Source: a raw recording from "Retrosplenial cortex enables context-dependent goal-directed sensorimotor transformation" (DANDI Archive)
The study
Thirsty head-fixed mice learn to lick for water after a brief whisker deflection only in one of two background noises; licking after a tone is always rewarded. The authors ask how context changes cortical activity from sensation to movement.

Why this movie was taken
One of many sessions, not chosen for what it shows. Awake mouse PB187, left dorsal cortex through the skull, widefield jRGECO1a (brighter = more population calcium; blood volume also matters). A blue laser excites inhibitory neurons (VGAT-ChR2, inferred) to silence one site per trial; a bright spot under it is artefact. One dF/F panel, -3.5% black to +8.5% white, no haemodynamic correction, 0.1 s per frame (5 averaged). Anterior right, lateral up, midline at bottom; top right is outside the brain. Four 5 s trials are joined, with jumps at 5, 10 and 15 s; brown noise (whisker unrewarded). Laser lasts 1 s from each event: 1 s whisker, lick ~1.3 s, laser (x 49%, y 46%); 6 s no stimulus, no lick, laser (16,46); 11 s tone, lick ~11.4 s, water, control laser off left edge; 16 s whisker, lick ~16.2 s, no water, same control. Approximate sites: whisker S1 (36,42), S2 (34,26), auditory (26,18), tongue/jaw S1 (61,41), tongue/jaw M1 (74,52), whisker M1/M2 (70,81), retrosplenial (43,90).

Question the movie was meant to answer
Where and when does brightness change around each stimulus, lick and laser period, and does this differ between trials and laser sites?

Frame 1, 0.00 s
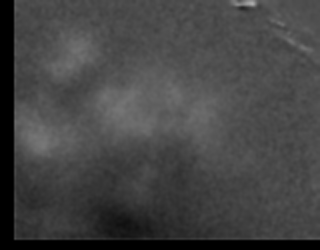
The left dorsal cortex of this awake, thirsty mouse holds the areas that could turn a whisker deflection into a lick. In mice generally, whisker input arrives through the thalamus in barrel cortex (whisker S1), spreads to S2 and whisker motor cortex, and can recruit the tongue/jaw areas that help drive licking; tones reach the auditory cortex. Context, here brown noise in which the whisker goes unrewarded, should bias whether that chain ends in a lick. jRGECO1a reports summed calcium from many neurons and their processes, with blood volume mixed in. Exciting inhibitory neurons by laser should silence nearby excitatory cells, testing whether a site is needed.

One second before the first whisker stimulus, the cortex is already active but unevenly. Whisker S1 and the area around tongue/jaw S1 are mildly raised, as are a lateral patch near auditory cortex and a posterior one, probably visual cortex. Retrosplenial and neighbouring medial cortex are below baseline, while frontal motor areas sit close to it. This patchwork, about one or two percent either way, is probably spontaneous activity, perhaps with small whisker or body movements, although slow blood-volume change could contribute, particularly to the medial dip. Later responses must be judged against this uneven starting state.

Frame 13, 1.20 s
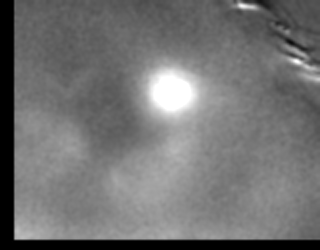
By 1.2 s much of the dorsal cortex has become active together, about 0.1 s before the recorded lick, probably combining whisker processing with preparation for movement or movement already under way. Calcium signal rises strongly in posterior, retrosplenial and parietal-medial cortex, and more modestly in whisker and tongue/jaw motor areas. The skull margin also shifts, which suggests the mouse is moving and may add some false brightness.

Whisker S1 and cortex just behind it stay near baseline while neighbours brighten. Inhibitory neurons driven by the laser could be suppressing them, but the trough lies to one side of the beam, so lateral competition or a brief, fading response is also possible. A small patch at whisker S1's posterior-medial border at 1.0 s may be an early whisker response, although it stands out by less than 1%. Activity directly under the beam cannot be read.

Earlier, posterior-medial cortex dipped deeply at 0.2 s and largely recovered by 0.4 s, then posterior cortex dropped to the display floor at 0.5 s and was back near baseline at 0.6 s. Both lulls are too fast for blood volume alone; repeated spontaneous pauses in firing are likelier.

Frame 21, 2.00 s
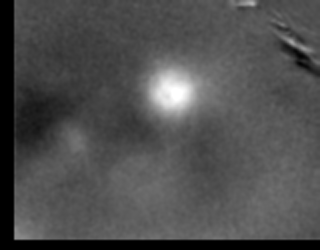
The broad activation now collapses, back to front. Whisker S1 and parietal-posterior cortex lose calcium signal first: around the lick, posterior-medial cortex is near its peak, but by 1.5-1.6 s whisker S1 is below baseline and the trough extends into posterior, probably visual, cortex. An arc through tongue/jaw motor and medial frontal cortex stays raised until about 1.7 s, plausibly reflecting licking and other movement, then fades.

The trough also moves. By 2.0 s whisker S1 has partly recovered, while posterior-lateral cortex, still relatively bright at 1.7 s, is now deepest, beside a small active patch. Because the beam stayed put, local laser silencing cannot explain the whole trough, weakening that reading. Network inhibition after excitation, or a travelling spontaneous lull, fits better; blood volume may add to the slower general dimming.

The lick occurred during the laser, so silencing this site did not prevent this unrewarded response, though one trial cannot show whether it made licking less likely.

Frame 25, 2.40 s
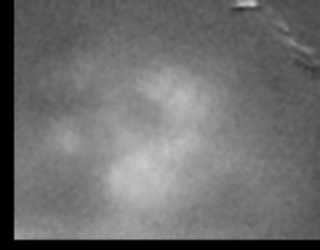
The cortex rebounds from its lull as the laser ends. Between 2.0 and 2.2 s calcium signal rises almost everywhere, and the deep posterior-lateral trough fills while the small active patch beside it, probably visual cortex, persists. Recovery reaches far beyond the beam, so release from local inhibition alone is unlikely to explain it; a spontaneous upswing or continued movement could contribute.

The rise is uneven. Parietal-medial cortex, perhaps including trunk or limb S1, brightens by 2.1 s, sags at 2.3 s and rises again at 2.4 s. It then joins the former beam site through an arc around a dimmer gap at whisker S1's anterior border.

The illuminated site fades over several tenths of a second, spreading and losing its round shape. Direct laser light should have gone, so the remainder may be rebound firing or lingering calcium in excited inhibitory neurons. Blue-light photoactivation of jRGECO1a, known from other work, could mimic either, so this is not clear evidence of rebound.

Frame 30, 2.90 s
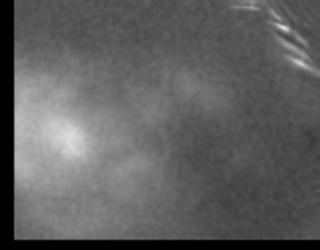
Activity now shifts backward: the central arc dies away as posterior cortex, probably visual, ignites. The arc is strongest and most continuous at 2.5 s, then fades until only weak remnants survive in parietal-medial and tongue/jaw S1-adjacent cortex at 2.9 s. Frontal motor areas settle near baseline. The parietal-medial end, well away from the beam, fades over much the same period as the former beam site, so a shared network event probably contributed alongside any laser after-effect.

The small posterior patch weakens at 2.5 s, rebuilds by 2.6 s and jumps at 2.8 s to roughly 6-7%. Cortex around it, out to the posterior edge, rises too and stays raised at 2.9 s as the core eases slightly. This local focus with a spreading surround suggests recurrent excitation, too abrupt for blood volume alone. No task event coincides; renewed skull-margin shifts from 2.6 s suggest movement, so arousal, visual input or spontaneous activity are possible drivers.

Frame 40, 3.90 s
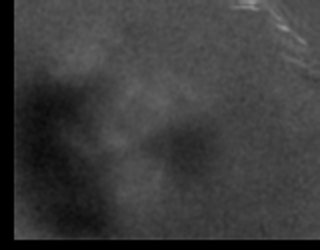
Posterior cortex, probably visual, sustains its active focus for most of a second, then abruptly falls silent. The surrounding activation fades by 3.2 s while the core persists to 3.7 s, so local firing probably continues within a shrinking active area. Posterior-medial cortex dims at 3.2 s, recovers, and dims again at 3.7 s. By 3.9 s the low has taken over the posterior cortex, dropping the former focus from roughly 4-5% to well below baseline. Frontal cortex stays near baseline, which argues against a global illumination change, and the speed argues against blood volume alone. Withdrawn excitation or strong network inhibition is likely.

Whisker S1 carries a modest patch at 3.1-3.4 s without a new stimulus, perhaps self-generated whisking. Parietal-medial cortex, possibly trunk or limb S1, then brightens at 3.6 s and fades. Cortex anterior-medial to the old beam site, possibly forelimb S1, dips at 3.2 s, recovers, and dips again at 3.9 s, so this is a recurring local lull rather than one continuous laser after-effect.

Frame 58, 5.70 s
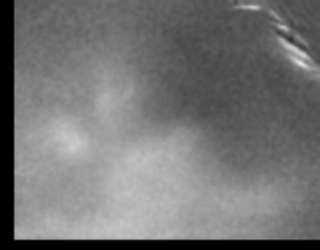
The first trial ends as posterior cortex climbs out of its lull. The trough withdraws from medial cortex by 4.3 s, is deepest in the probably visual area at 4.4-4.6 s, and largely fills by 4.8 s, like a local network pause that ends on its own.

The jump at 5 s opens a separate trial with mildly active central cortex, which falls into a lull by 5.1 s spanning the tongue/jaw areas and central-medial cortex. A brief burst between whisker S1 and tongue/jaw S1 breaks into it at 5.2-5.3 s. By 5.4 s the lull is a band over tongue/jaw S1 and M1, while whisker S1 brightens sharply without a stimulus, perhaps from self-generated whisking. By 5.7 s calcium rises across posterior, retrosplenial, parietal-medial and medial frontal cortex, with a focus in posterior cortex, and tongue/jaw areas return only to near baseline. The skull margin shifts too, so movement or arousal is a likely driver.

This resembles the 1.2 s activation yet has no stimulus or laser to drive it, so that earlier pattern need not have been whisker-driven.

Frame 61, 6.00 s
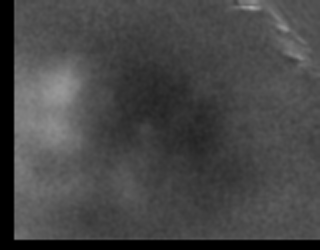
The spontaneous activation burns out just before the 6 s laser, collapsing roughly front to back. Medial frontal, parietal-medial and retrosplenial cortex already lose calcium signal at 5.8 s, while the posterior focus, probably visual cortex, surges to about 7% and a spot at whisker S1's posterior edge flares briefly. At 5.9 s a trough forms just medial to tongue/jaw S1, and by 6.0 s it has spread back through whisker S1, leaving two weaker active patches posteriorly. A drop from roughly 5% to near baseline in medial cortex within 0.3 s suggests withdrawn excitation or network inhibition, more than blood volume alone. The skull margin also settles, so movement may be ending.

The more lateral of the two remaining patches coincides with the beam site, so it may already include the onset of the laser artefact. The decline began earlier, so the laser did not start this lull. Inhibition will be driven into a network that is already collapsing, and further dimming would not by itself demonstrate silencing.

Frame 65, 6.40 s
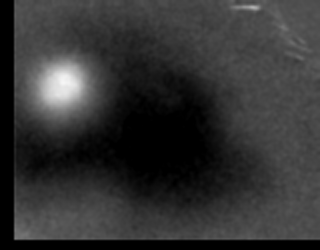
Cortex falls deeper into its lull, in two waves rather than one laser-shaped dip. By 6.1 s, as the laser spot appears over posterior cortex, retrosplenial and parietal-medial areas drop steeply and cortex at whisker S1's anterior border is also 1-2% low. By 6.2 s most of the medial part rebounds and that anterior border returns to baseline, where a small patch holds through 6.3 s. By 6.4 s the patch is lost again, as a trough reaching the display floor opens across central cortex near whisker S1, leaving frontal cortex only about 1% low.

This fluctuation under a steady beam, deepest well away from it, suggests recurring network inhibition or withdrawn excitation. The first trial's post-activation trough was similar, although lost visual output could contribute here. The better candidate for local silencing is the band just medial to the beam, which stays low while retrosplenial cortex recovers, yet it does not encircle the beam.

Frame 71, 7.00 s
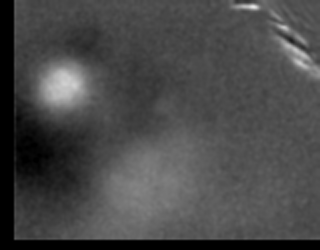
The lull bottoms out and then lifts from front to back while the laser stays on. It is most extensive at 6.5 s, running from central cortex to the posterior edge and briefly into posterior-medial cortex. Cortex around tongue/jaw S1 recovers from 6.6 s, then parietal areas, with whisker S1 back near baseline at 7.0 s. Because the beam persists throughout, steady silencing alone does not readily explain the central trough; a network pause with returning excitation fits better. Silencing cannot be excluded farther back, since driving inhibitory neurons is known to suppress pyramidal cells about 1 mm beyond the neurons it excites (PMC6892606).

Between 6.9 and 7.0 s, parietal-medial cortex, possibly trunk or limb S1, jumps to about 2% above baseline as the skull margin shifts again, so movement or arousal may be driving it.

Posterior cortex medial to the beam remains deeply low, with only a faint dip near auditory cortex on the lateral side. Local silencing may prolong this low, but the first trial's lull also ended last in posterior cortex without a laser, which keeps that reading uncertain.

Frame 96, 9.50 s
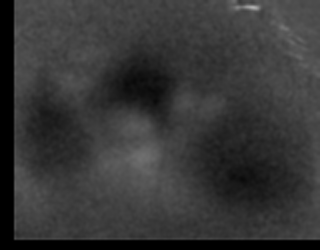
The cortex surges broadly as the laser ends, then breaks into local patches that switch between active and quiet. Parietal-medial cortex reaches about 4% by 7.1 s, and the deep low medial to the beam fills and rises to about 3% by 7.2 s. Release from inhibition may contribute there, since rebound firing follows such silencing (PMC6892606), but parietal-medial cortex was already rising under the beam, so a spontaneous or movement-related upswing explains the wider event better. By 7.8 s most of it is gone.

Posterior cortex, probably visual, then alternates: low at 7.9-8.1 s, a focus of about 4% at 8.7 s, low again by 8.9 s and at 9.4-9.5 s. Whisker S1's anterior border alternates on its own schedule: low at 8.2 s, active at 8.5-8.6 s, low at 8.7-9.0 s, a flare to about 4% at 9.1 s, then about 3% below baseline at 9.3 s. Brief whisker-related firing followed by network inhibition could produce this, and such reversals are too fast for blood volume alone.

A broad lull at 9.3 s also takes tongue/jaw and frontal motor cortex, and lasts near whisker M1/M2 to 9.5 s, so frontal cortex is not exempt. No laser or stimulus coincides.

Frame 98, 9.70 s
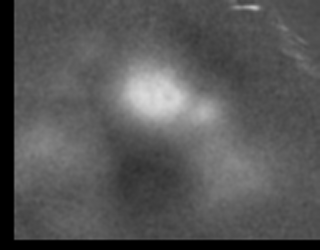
Somatosensory cortex reverses from its deepest lull to an intense local burst in 0.2 s. At whisker S1's anterior border, calcium signal climbs from about 3% below baseline to 1-2% above by 9.6 s, then to roughly 6-7% by 9.7 s, and a smaller focus ignites at tongue/jaw S1. The accelerating rise suggests recurrent excitation, possibly sharpened by rebound from the preceding inhibition, and is too fast for blood volume alone.

Other areas reverse as well. Posterior cortex, probably visual, and frontal cortex near whisker M1/M2 leave their lulls by 9.6 s, while parietal-medial cortex, previously raised, falls into a trough. Retrosplenial cortex dips only briefly. Paired sensory and motor activation fits the known S1-M1 loop, so self-generated whisking or face movement is plausible; the slight skull-margin shift is compatible, but no behaviour is shown.

With no stimulus and the laser off for over 2 s, spontaneous activity can match an evoked response in strength.

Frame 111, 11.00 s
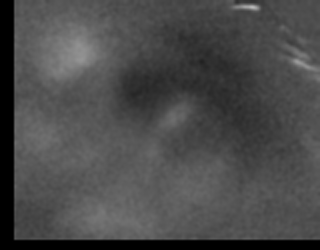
The third trial starts with somatosensory cortex in rapid turnover, and the tone may just be reaching auditory cortex. In the old trial the burst drops to about 2-3% by 9.9 s and the parietal-medial trough fills, while cortex near whisker M1/M2 stays raised, a coordinated burst that ends itself.

In the new trial, the anterior border of whisker S1 starts as a trough flanked by active cortex, deepest at 10.2 s. Broad activation peaks near tongue/jaw S1 at 10.4 s. By 10.6 s it contracts to an arc through whisker S1, then dims as a lull spreads through tongue/jaw S1 and M1 by 10.9 s, sparing a small spot at 11.0 s. This looks like local excitation chased by network inhibition or withdrawn drive, perhaps tied to self-generated movement.

A spontaneous patch posterior to auditory cortex peaks at about 3% at 10.4 s and fades to under 2% by 10.9 s. At 11.0 s a new peak of about 3% appears farther forward, at the auditory site itself. That change of place and timing suggests an early tone response rather than growth of the old patch, although slight movement at the skull margin and stray light from the control laser remain possible contributors.

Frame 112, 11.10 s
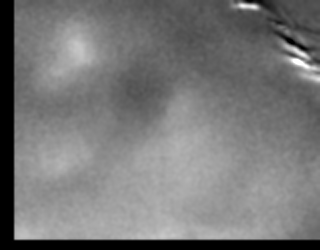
The cortex switches from a patchy lull to broad activation within 0.1 s, shortly after the tone and about 0.3 s before the recorded lick. Retrosplenial, parietal-medial and medial frontal cortex climb from about 1% to roughly 4%, and tongue/jaw S1 and M1 leave their trough to reach nearly 3%. This spread beyond auditory areas suggests arousal and movement preparation or onset added to the sound response; the skull margin shifts strongly, so motion may add false brightness. The rise is not graded from the control laser's side, so stray light cannot readily explain it.

The patch at the auditory site sharpens to about 5-6%, strengthening the case for tone-evoked firing. A posterior focus, probably visual, also rises.

Whisker S1 and its anterior border climb least, to only about 0.5-1.5%. That resembles the whisker trial at 1.2 s, but here no laser hits cortex, further weakening laser silencing as the cause of that gap.

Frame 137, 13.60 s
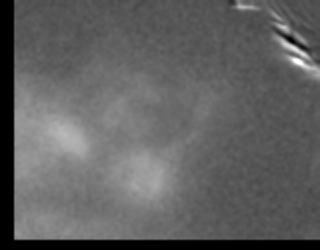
The lick and water delivery sustain a sensorimotor state that began before the lick, as the early tone response ends. A central-medial focus, probably limb S1, reaches about 7-8% by 11.2 s, 0.2 s before the recorded lick, suggesting body movement or posture change ahead of it. The patch at the auditory site is gone by 11.5 s, which fits a transient sound response. By then tongue/jaw S1 has joined at about 7-8%, and the medial focus has shifted back into parietal-medial cortex, possibly trunk or limb S1, with a weaker arc through tongue/jaw M1 into frontal cortex. Both foci exceed the display ceiling at 11.7 s and last to about 12.3 s, plausibly fed by drinking licks, mouth feedback and body movement, although only the first lick is recorded.

By 12.8 s frontal motor cortex is near baseline. Whisker S1, among the least active areas at 11.5 s, becomes mildly active as its neighbours decline. Parietal-medial cortex weakens but never falls quiet, whereas posterior cortex, probably visual, drops to about baseline at 12.9-13.0 s and reactivates to about 5% by 13.6 s, so this is not a uniform blood-volume decline.

The first trial's activation collapsed sooner, but it lacked water and had laser near tongue/jaw S1, so reward and silencing cannot be separated.

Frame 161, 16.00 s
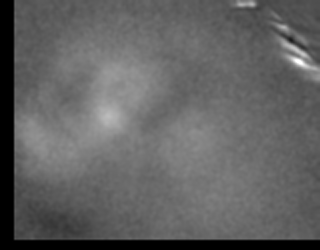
The third trial's drinking-period activity flares once more and ends. Parietal-medial and posterior (probably visual) cortex peak together at about 7% at 13.8-13.9 s, with retrosplenial and tongue/jaw areas also raised and a strong skull-margin shift, so another bout of body movement is a likely driver and may add false brightness. A spot beside tongue/jaw S1 follows at 14.4-14.5 s as both weaken. By 14.8 s posterior cortex has fallen below baseline while the spot persists, so this is another regional lull, likely from withdrawn excitation or network inhibition.

The fourth trial opens quietly. By 15.3 s retrosplenial cortex and whisker S1's anterior border dip below baseline, and tongue/jaw S1 rises to 3-4% by 15.5 s, then subsides. At 16.0 s, as the whisker is deflected, a compact focus of about 5% appears at whisker S1's posterior-medial border, with a broader glow toward S2. It matches the small patch at 1.0 s, strengthening that as an early, barrel-sized thalamic response. However, a fainter patch of about 3% already sits there at 15.9 s, so self-generated whisking probably contributes; the skull margin moves by 16.0 s as well. Posterior-medial cortex remains low, so broad activation has not begun, 0.2 s before the lick.

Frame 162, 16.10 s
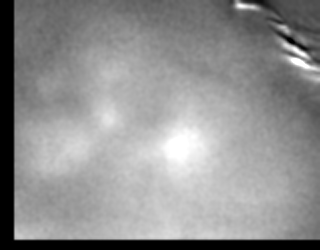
Cortex goes from a local whisker response to widespread activation within 0.1 s, about 0.1 s before the recorded lick. Calcium signal rises to about 5% or more across parietal-medial, retrosplenial and frontal motor cortex, including around whisker M1/M2. Activity is strongest in central-medial cortex, probably limb or trunk S1, which leaps from near its surroundings to above the display ceiling, at the same place as the focus that preceded the tone-trial lick. That location suggests limb or body movement joining lick preparation, rather than whisker input alone. Stronger skull-margin shift supports movement and may add false brightness, but would not readily produce this compact focus, and the control laser cannot explain it.

Whisker S1's small focus persists and brightens in place to about 7%, supporting stimulus-driven firing, while a weaker patch near S2 could reflect its onward spread; whisker S1 and S2 are the first areas to respond in similar tasks, before motor, parietal and limb/trunk areas (PMC8285666). Cortex between the whisker and central foci reaches 4-5%, so here the gap is shallow, not the near-baseline gap of 1.2 s. Whisker-related activity appears before the broader activation, although movement may already have begun.

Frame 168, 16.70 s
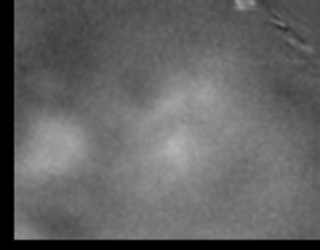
The lick brings a handover within somatosensory cortex, then an early shutdown. The central-medial focus, probably limb or trunk S1, is largest at 16.2 s, as the lick is recorded. Meanwhile, a second patch emerges near tongue/jaw S1, becoming distinct by 16.3 s. Mouth feedback and continuing licking or face movement plausibly drive it. Whisker S1's small focus fades through 16.3 s, consistent with a brief stimulus response. As the central focus weakens, the second contracts and shifts toward whisker S1's anterior border, peaking at 16.6 s at about 8%.

By 16.7 s it has lost roughly half its signal, while posterior cortex, probably visual, stays active. So fast a fall suggests withdrawn drive or network inhibition, but movement ending at the skull margin may exaggerate it.

The rewarded tone trial kept comparable foci 0.5 s after its lick. This unrewarded trial collapses without laser on cortex, favouring missing water over silencing, though the stimuli differ and each is one trial.

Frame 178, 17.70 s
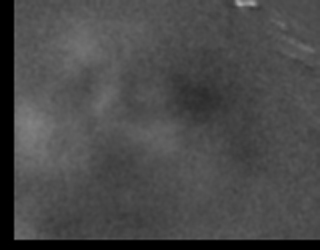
The lick-related activation breaks into small, short-lived foci that take turns firing and falling silent. A focus at whisker S1's anterior border flares again to about 5% at 16.8 s before fading. Frontal and medial cortex subside towards baseline by 17.0 s, and the central-medial focus, probably limb or trunk S1, is gone, leaving patches at whisker S1's medial border and at tongue/jaw S1. A band joins this region at 17.2 s, then contracts by 17.4 s to a compact focus of about 3% at whisker S1's anterior border, which holds to 17.6 s. Within the next 0.1 s the focus vanishes and a trough opens over neighbouring tongue/jaw S1. Posterior cortex, probably visual, reverses as sharply, from active at 17.2 s to low by 17.4 s, while cortex beside the auditory site goes from low to mildly active. Local excitation followed by network inhibition or lost drive fits better than blood volume; residual licking or whisking may contribute.

The control laser's end at 17.0 s brings no broad surge like those near 2.2 and 7.4 s, so a laser after-effect there regains some plausibility, though starting states differed.

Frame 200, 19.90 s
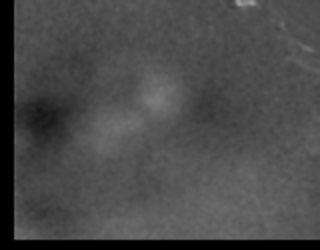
Tongue/jaw cortex goes from lull to burst and back, with no stimulus or laser to drive it. By 18.1 s the trough over tongue/jaw S1 deepens and extends into tongue/jaw M1 and medial cortex, while whisker S1 and posterior cortex, probably visual, stay active. An incomplete ring of activity at whisker S1's anterior border at 18.4 s is swallowed at 18.5-18.6 s, when the lull becomes its broadest, covering somatosensory, central-medial and frontal motor cortex but sparing posterior cortex. It lifts within 0.2 s as retrosplenial, parietal-medial and frontal cortex brighten at 18.7-18.8 s, with a skull-margin shift that indicates movement.

Whisker S1's anterior border falls silent again at 19.0 s, and by 19.2 s tongue/jaw S1 ignites beside it, connected to M1 by a raised band. The burst peaks at about 6% at 19.4 s and fills that silent region by 19.5 s, while posterior cortex drops below baseline. Recurrent excitation across the known S1-M1 loop, perhaps with face movement or unrecorded licking, fits this sequence; network inhibition or lost drive probably ends it. By 19.9 s weaker patches remain around whisker S1.

Spontaneous or movement-related activity can therefore resemble both lick activation and apparent silencing, so these single trials cannot isolate context or laser effects.

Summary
Sensory input, spontaneous activity and movement share this cortex, and jRGECO1a shows local populations alternating between bursts and lulls. A small focus appears at whisker S1's posterior-medial border with whisker deflection (very weak at 1.0 s, clear at 16.0 s), although a fainter patch was already there at 15.9 s. Within 0.1-0.2 s, activity spread through parietal-medial, retrosplenial and frontal motor cortex, just before the recorded licks. The tone coincided with a new patch at the auditory site and similar spread at 11.1 s. A central-medial focus, probably limb S1, preceded both the tone lick (11.2 s) and the last whisker lick (16.1 s); tongue/jaw S1 joined around licking, probably reflecting mouth feedback. After water, parietal-medial cortex stayed active beyond 13.6 s, while posterior cortex fell quiet at 13.0 s and reactivated. The unrewarded lick trials had largely collapsed by 2.0 and 17.0 s, although the first rebounded to about 5% in parietal-medial cortex by 2.5 s. Comparable events needed no stimulus: broad activation at 5.7 s, lulls at 0.5, 3.9 and 18.5 s, and a burst at 9.7 s. Skull-margin shifts accompanied much of the broad activation, linking it to movement or arousal while adding possible false brightness.

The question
Partly. Timing and place are fairly clear: a whisker S1 focus preceded widespread activation (16.0-16.1 s), an auditory patch accompanied the tone (11.0-11.1 s), central-medial cortex led the licks, and tongue/jaw S1 joined around licking (11.5, 16.2-16.6 s). Trials differ, with longest activation after water, but stimulus, reward and laser vary together. Laser effects are not resolved: at 1-2 s the trough moved away from the fixed beam and the lick still occurred; at 6-7 s the lull began beforehand, and its central part lifted under the beam. Posterior cortex medial to that beam is the best silencing candidate, staying low until the laser ended and then rising about 5% in 0.2 s, as release and rebound would predict (PMC6892606). However, a comparable posterior lull occurs in another no-stimulus trial of this mouse with the beam off cortex. All trials had brown noise, so context cannot be tested.

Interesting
1. Strong activity often ended in a local trough within tenths of a second (3.7-3.9, 17.6-17.7 s), and troughs could flip into bursts (9.5-9.7 s). This could be recurrent excitation checked by inhibition, or a quiet-wakefulness rhythm. A calcium-insensitive tdTomato session lacks such fast local patches, which favours a neuronal origin. I am confident of the pattern, not the cause. Haemodynamic correction, face and pupil video, and recordings of excitatory and inhibitory cells would test it.

2. Cortex at or near whisker S1 brightened less than its neighbours during broad activation, with laser (1.2 s) and without laser on cortex (11.1 s), but whisker S1 itself reached about 6% at 16.1 s, leaving only a shallow gap. Movement-related or lateral inhibition, or simply absent whisker drive, could explain this; low to moderate confidence, because the gap's position and depth varied. Mapping barrels and aligning many trials to whisking and licking onset would help.

3. Parietal-medial cortex stayed active more than 2 s after the rewarded lick (13.6 s), with another peak of about 7% at 13.8-13.9 s during a strong skull-margin shift. Drinking posture, limb movement or reward arousal could sustain it; low confidence, from one trial. Omitting water on some tone trials, with body video, would separate these.

